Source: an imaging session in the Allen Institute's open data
# One picture in eight slowly switches on a patch of VIP interneurons

For most of an hour, nine inhibitory neurons in a mouse's primary visual cortex were quiet while photographs flashed in front of the animal. Every few minutes they surged together, for up to 15 seconds. The surges look like bouts of arousal, which this cell type is known to follow. But every large, long surge in that hour began while the same photograph was being shown.

The cells answered that picture's first flash only weakly. They gathered strength over seven to ten repeats, long after the mouse had noticed the picture, and they stopped within about a second when another replaced it. In this one mouse, the picture largely decided whether the cells could be strongly active. Repetition and the animal's state shaped how active they became.

## The circuit and the experiment

The cells are VIP interneurons, named for vasoactive intestinal peptide. Other work has established that they mainly inhibit another class of inhibitory neuron, the somatostatin cells, which in turn inhibit the dendrites of excitatory pyramidal cells. Active VIP cells can therefore release a brake on the local cortex. Somatostatin cells inhibit VIP cells in return, and models show that this mutual inhibition can amplify a weak input or act as a switch (Hertäg and Sprekeler, 2019, PLoS Computational Biology).

Experience changes what VIP cells do. In the task used here, novel pictures drive them. Familiar pictures suppress them, and their activity instead climbs during the gaps between pictures (Garrett and colleagues, 2020, eLife). This session falls between those stages. The mouse, a six-month-old male, had learned the task on other photographs and had met the present eight in only two earlier sessions.

Each picture appeared for a quarter of a second, every three-quarters of a second, with grey in between. It repeated for a block of typically 26 flashes and then changed. Licking after a change earned water. About 3% of flashes were left out. Five minutes of grey screen came before and after the task, and a short film ended the session.

The mouse caught 89 of 119 changes, but it was impulsive and spoiled 83% of trials by licking early. It did use its eyes: after a pause of three seconds or more, it licked to 74% of changes and 37% of repeats. It mostly stood or took short bursts of steps, running more toward the end.

The nine cells lay 175 micrometres deep, up to 350 micrometres apart, and carried the calcium indicator GCaMP6f. Activity below means percentage brightening over a moving baseline, averaged across the nine unless stated otherwise. That baseline hides some steady activity, which raw fluorescence, measured above the resting level, retains. A faint trace of screen light in the recording confirmed the stimulus timing to within one frame, 32 milliseconds. No somatostatin or pyramidal cells were recorded, so every mechanism offered here is an inference.

## Nine cells share one preferred picture

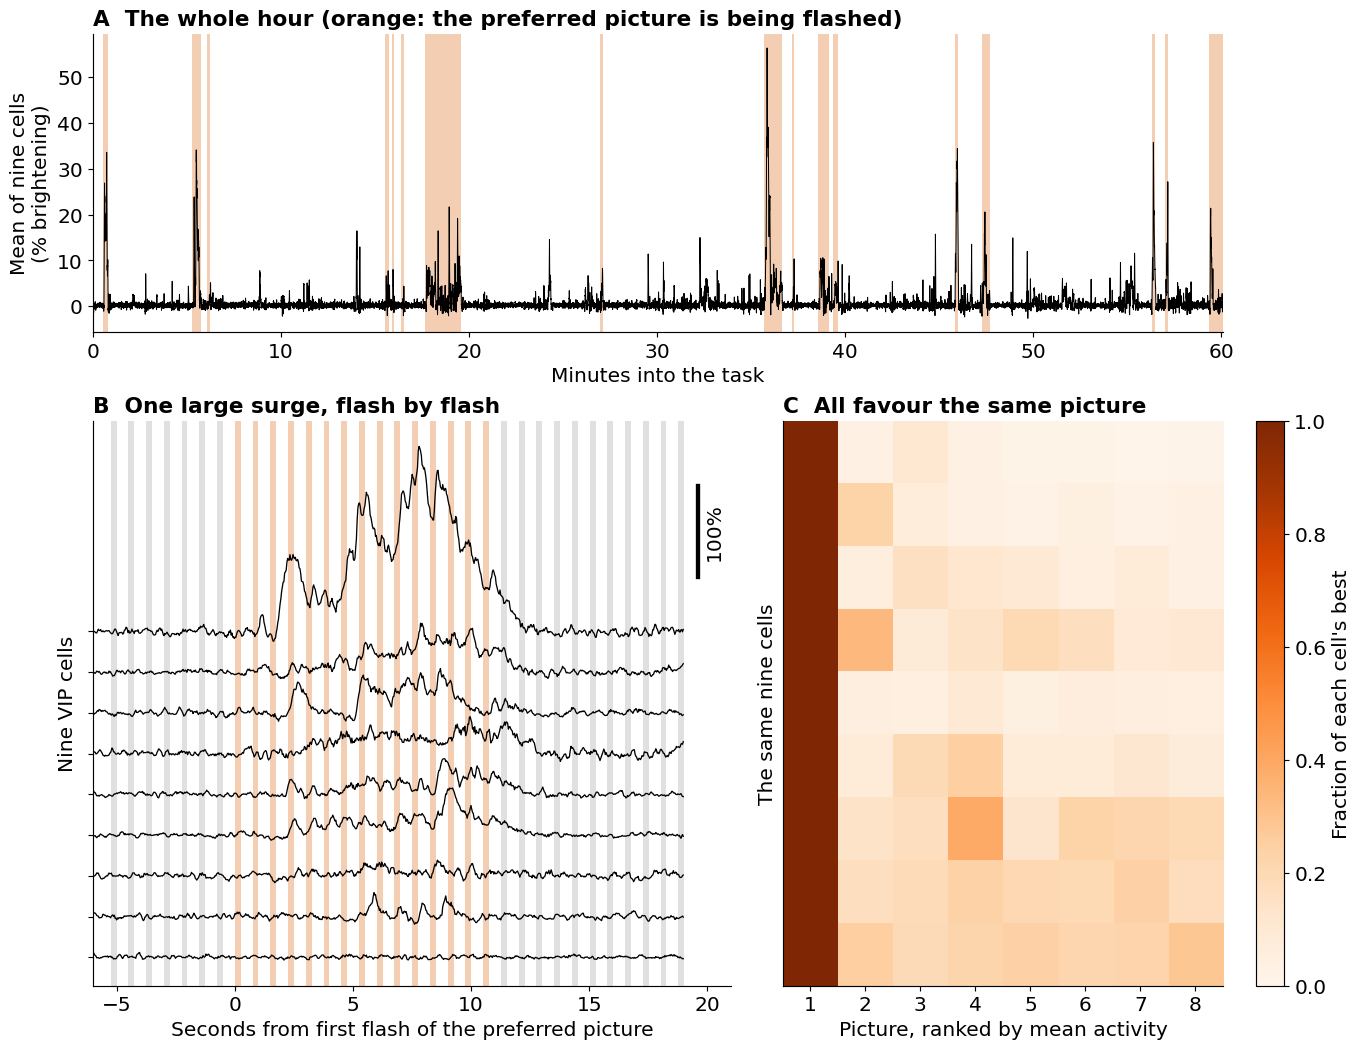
All nine cells were most active during the same photograph, called the preferred picture from here on. They brightened by 5.3% on average while it was being flashed, against 0.3 to 0.7% for each of the other seven. Its blocks filled 12% of the task and held 68% of the firing inferred from the calcium signals. Nine surges during the task stayed above 6% for longer than three seconds, and all nine began during this picture. Raw fluorescence also showed weaker episodes during the others.

The preference was dependable across the picture's 17 blocks. Eight cells individually exceeded what shuffling pictures among blocks produced. All nine chose the same picture in two separate, alternating sets of blocks, and still did so without four of the largest surges. The signal came from the cell bodies, which brightened 8 to 56 times more than the tissue around them. Sideways movement of the brain predicted none of it.

Why this picture? The photographs were not available for inspection, so there are only guesses. VIP cells in this area are known to favour weak contrast and often to be suppressed by strong contrast, while somatostatin cells do the opposite (Millman and colleagues, 2020, eLife). Nine neighbours look at roughly the same part of the screen. If the preferred picture has only faint texture there, it could excite them without recruiting much inhibition. Alternatively, it may be the last of the eight still treated as novel. The first explanation predicts that VIP cells looking at another part of the screen would favour another picture.

## The response rises slowly and stops fast

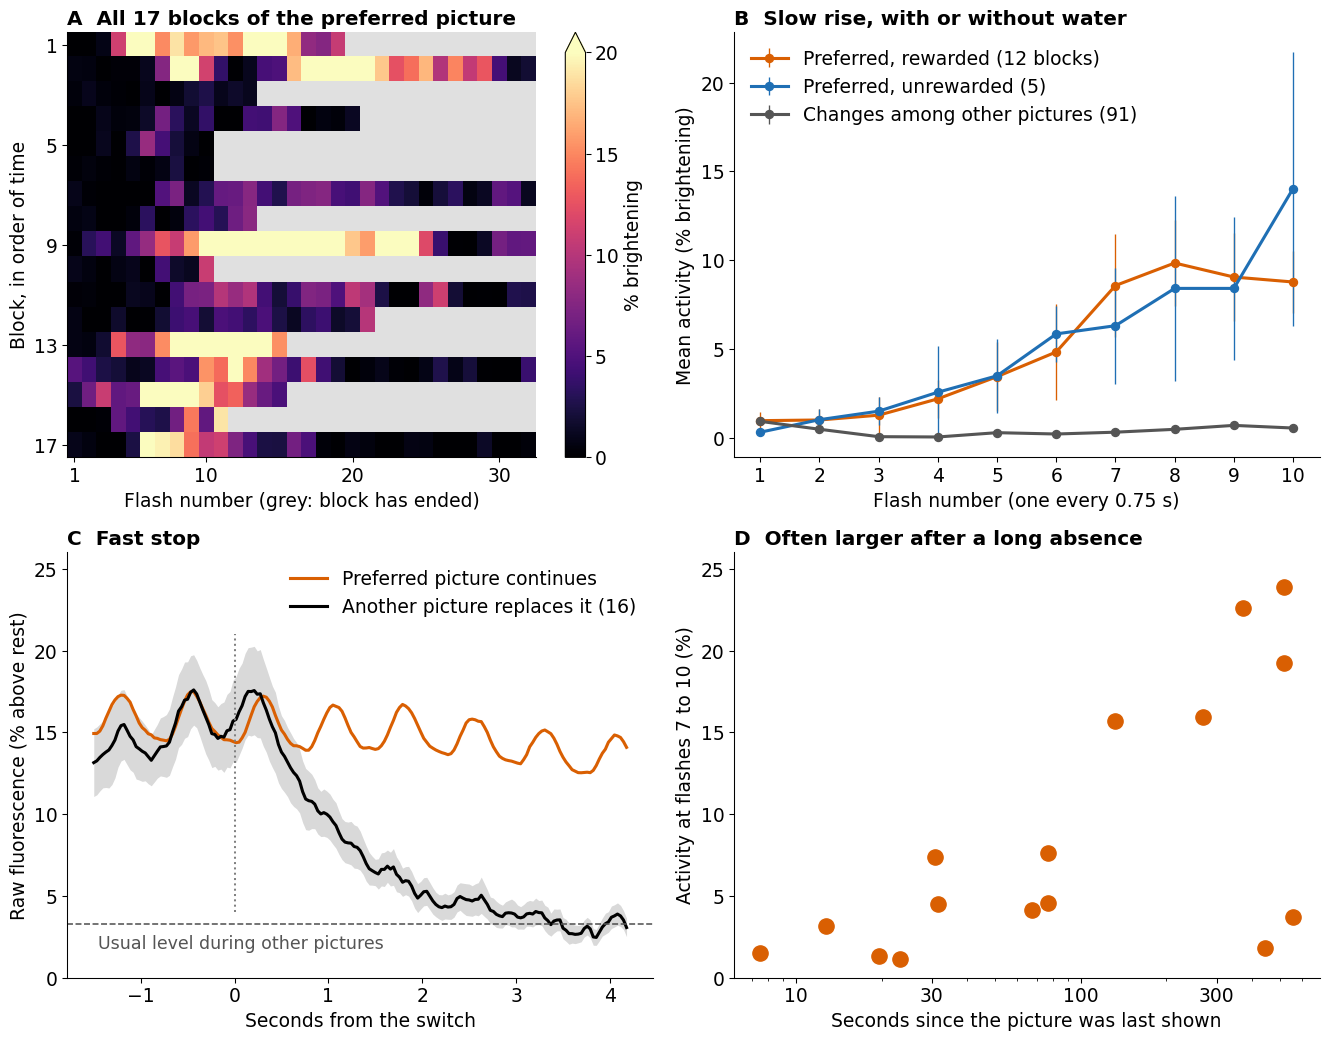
On its first flash, the preferred picture left activity at only 0.8%, against 0.9% for changes among the other pictures. The cells did register it: raw fluorescence stepped up at once in every block, by 2.3% on average against 0.8% for other changes. Activity then climbed from 1.0% over the first three flashes to 9.1% over flashes seven to ten. It rose in all 17 blocks, though by very different amounts. In the 15 blocks where it passed 5%, it took a median of 3.7 seconds to get there. The mouse, when it caught a change to this picture, licked after about 0.4 seconds.

Drinking is an obvious suspect for the delay, since a rewarded mouse spends about four seconds at the spout. Yet the rise was almost the same in the 12 blocks that began with water, from 1.1 to 8.9%, and the five that did not, from 0.9 to 9.5%, although two large surges carry that last average. Nor was the indicator simply accumulating calcium. Brief responses in these cells fell by half in about half a second, and inferred firing itself grew about eightfold.

The surge did not hold its height. In each of the six blocks lasting 30 flashes or more, it sank while the picture kept repeating, on average from 13% at flashes 8 to 16 to under 3% from flash 25 onward. The mouse also slowed in five of them, but the fall remained when only moments of movement were compared. The cells settled on a plateau rather than falling silent: raw fluorescence dropped from 26 to 12%, still well above the 3% usual during other pictures.

A new picture ended the surge much faster. The cells were still active during the newcomer's first flash, but no firing was detected in any cell during its second or third, across all 16 such switches. Raw fluorescence, which lags firing, fell from 16% to under 6% by the third flash and reached its usual level in about three seconds. At equally active moments when the preferred picture continued, it stayed near 15%.

A plausible cause of the slow rise is inhibition wearing off. During a sustained stimulus, most somatostatin cells in this area weaken over a few seconds while VIP cells strengthen (Heintz and colleagues, 2022, Nature Communications). Each repeat may tip the contest a little further toward the VIP cells, which then suppress their rivals and gain further. A new picture would bring fresh input to the somatostatin cells and tip it back. If so, the circuit carries its history across the half-second grey gaps.

## The cells may remember the picture for minutes

Surges were larger when the preferred picture had been away for longer. When it returned within two minutes, activity at flashes seven to ten averaged 4.0%, over nine blocks. After longer absences it averaged 14.4%, over seven. The rank correlation between absence and size was 0.62 (p = 0.01), and it was no weaker after allowing for running, pupil size and time in the session.

This is the most tentative finding. It rests on 16 returns and was noticed after the fact, and two absences of more than seven minutes were followed by only small responses. If real, it suggests a second and slower process that opposes the first: repetition strengthens the response over seconds, then leaves it depleted for minutes. Slowly recovering synapses that carry this particular picture could explain both the fading within a block and the weak response to an early return.

## Running scales what the picture allows

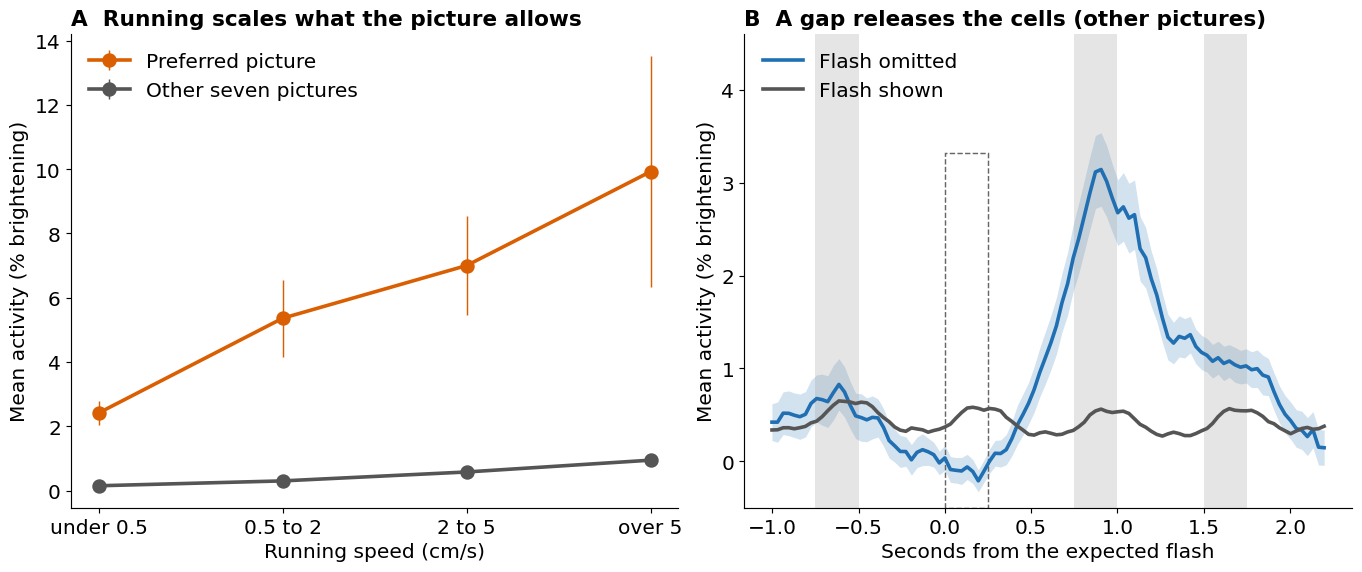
Running raised activity, as expected of VIP cells, but its effect depended on the screen. During the seven other pictures, going from standstill to more than 5 centimetres per second lifted the cells from about 0.2 to 1.0%. During the preferred picture it lifted them from 2.4 to 9.9%. The moving baseline exaggerates this contrast; in raw fluorescence, running added about three times as much during the preferred picture. On either measure, the cells were more active with a still mouse viewing that picture than with a running mouse viewing the others.

Running, pupil size and licking together predicted only 4% of the flash-to-flash variation in activity in held-out blocks. Picture identity predicted 18%, and picture with repeat number 30%.

State cannot be dismissed, however. From the fifth to the sixteenth flash of the preferred picture, the mouse moved faster than at the same point in other blocks, 3.2 against 2.2 centimetres per second, and its pupil was about 5% wider. Picture combined with behaviour predicted up to 28%, nearly as much as picture with repeat number. Part of the rise may therefore be arousal that this picture lets through. It is probably not the whole rise: with the mouse moving in both cases, flashes one to four gave 1.5% and flashes 8 to 16 gave 13%.

The grey screen, though shown only outside the task, suggests that the other seven pictures actively hold the cells down. With no picture at all, the cells produced about seven long surges in ten minutes, most of them smaller than those in the task. Late in the session, with the mouse running, raw fluorescence stood 7% above a fixed baseline during the seven pictures, about 17% on plain grey, and 21% during three blocks of the preferred picture. The film gave 6%. The same suppression appeared with the mouse still. Much of what makes the preferred picture special may thus be that it fails to suppress. It also seems to excite: once a block was under way, each flash added a pulse of about 2% that peaked after 0.3 seconds and was largely missing when the flash was omitted.

## Gaps release the cells, and water does little

The cells also showed the response known from familiar pictures. Across 150 omitted flashes, eight of the nine brightened reliably. Activity began climbing about 0.4 seconds after the flash was due and peaked near 3% at 0.9 seconds, just after the next picture arrived and cut it short. A smaller version occurred with the mouse standing still. The average hides great unevenness, since the largest tenth of omissions supplied 59% of the total response.

This climb need not signal a violated expectation. Cells that are more active on grey than during most pictures would do the same whenever the grey lasted longer than usual. Either way, on the third session with these photographs, the same cells showed the familiar-picture pattern during gaps and something like the novel-picture pattern for one photograph.

Changes among the other seven pictures drew a small, brief rise of 0.9%, against 0.1% for the preceding repeat, whether or not the mouse responded. Water added nothing detectable. After 71 rewarded changes, activity during drinking was 0.2%, compared with 0.3% beforehand. Reward recruits VIP cells across the cortex in mice learning an auditory task (Szadai and colleagues, 2022, eLife). Here the reward may have been too routine, or the pictures may have suppressed the response.

## Neighbours fluctuate together

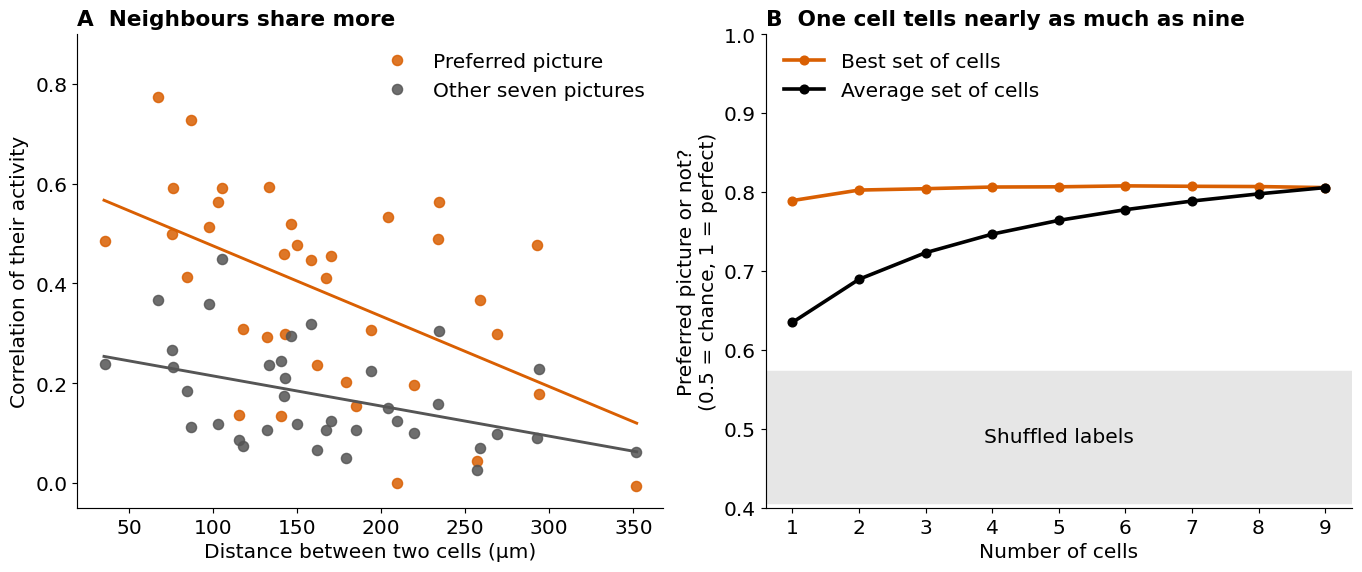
Beyond sharing a preference, the cells shared their fluctuations. During the preferred picture, the average pair had a flash-by-flash correlation of 0.38, and a single common pattern held 46% of the variance. During the other pictures the correlation was 0.17. With repeat number, running, pupil, licking and brain movement accounted for, the values were still 0.29 and 0.16, where chance would give less than 0.04.

Sharing fell with distance. During the preferred picture, pairs closer than 150 micrometres correlated at 0.47 and more distant pairs at 0.30 (p = 0.005). The same gradient appeared during the other pictures, and it survived subtraction of the surrounding glow. A brain-wide arousal signal alone would have no reason to weaken over such short distances. Local excitatory input, or release from the same nearby somatostatin cells, would produce this pattern. Nine cells are too few to say whether they form distinct groups, and a slow drift of focus could contribute to the gradient.

## One cell tells nearly as much as nine

Because the cells carry much the same message, pooling them adds little to the best one. On a scale where 0.5 is chance and 1 is perfect, all nine distinguished single flashes of the preferred picture from the rest with a score of 0.81 in held-out blocks. An average cell scored 0.64 and an average trio 0.72, while the best cell alone reached 0.79. Raw fluorescence, which keeps the plateau, told more: about 0.93 for either the nine or the best cell, and 0.81 for an average one.

Timing mattered more than numbers. The nine were at chance over the first three flashes, or a little above it in raw fluorescence, and reached 0.92 over flashes 8 to 16. They named the other seven pictures correctly only 21% of the time, or 28% in raw fluorescence, where guessing gives 14%.

Three cells stood out. The most informative one, which led in both halves of the session, stayed active most steadily through the preferred picture, yet dimmed as promptly as the rest when it left. It also gave small, reliable pulses to a second photograph. The strongest cell brightened by as much as 240% and had a different second choice. A third followed the animal's state most closely, rising on the grey screen from 16% above a fixed baseline at rest to 39% during running. These differences hint that each cell has private inputs beneath a common gate.

None of this was measurably related to the mouse's success. Activity just before a change did not predict whether it would be caught. The mouse detected 10 of 15 changes away from the preferred picture, when the cells were usually active, and 79 of the 104 others, a difference well within chance.

## What this suggests about the circuit

These cells came on too slowly to announce the preferred picture, and they said little about the others. During the task, their surges marked a particular situation: one scene had been repeating for several seconds, especially while the mouse was moving, and perhaps especially when it had not been seen lately. If they inhibit somatostatin cells as VIP cells generally do, this patch of cortex had its dendritic brake eased on a blank screen and during one picture, and largely kept on during the other seven. Whether such episodes boost a weak image, or open a window for learning about it, is a guess that needs recordings from their targets.

The evidence is nine active cells in one patch of one mouse. During the hour one cell lost more than half its brightness against its surroundings and another nearly tripled, probably because the focus drifted, so changes in which cells joined a surge cannot be trusted. The shared preference, though, was clear in both halves of the session. An average over all pictures, or over first flashes alone, would have shown these neurons as barely visual.

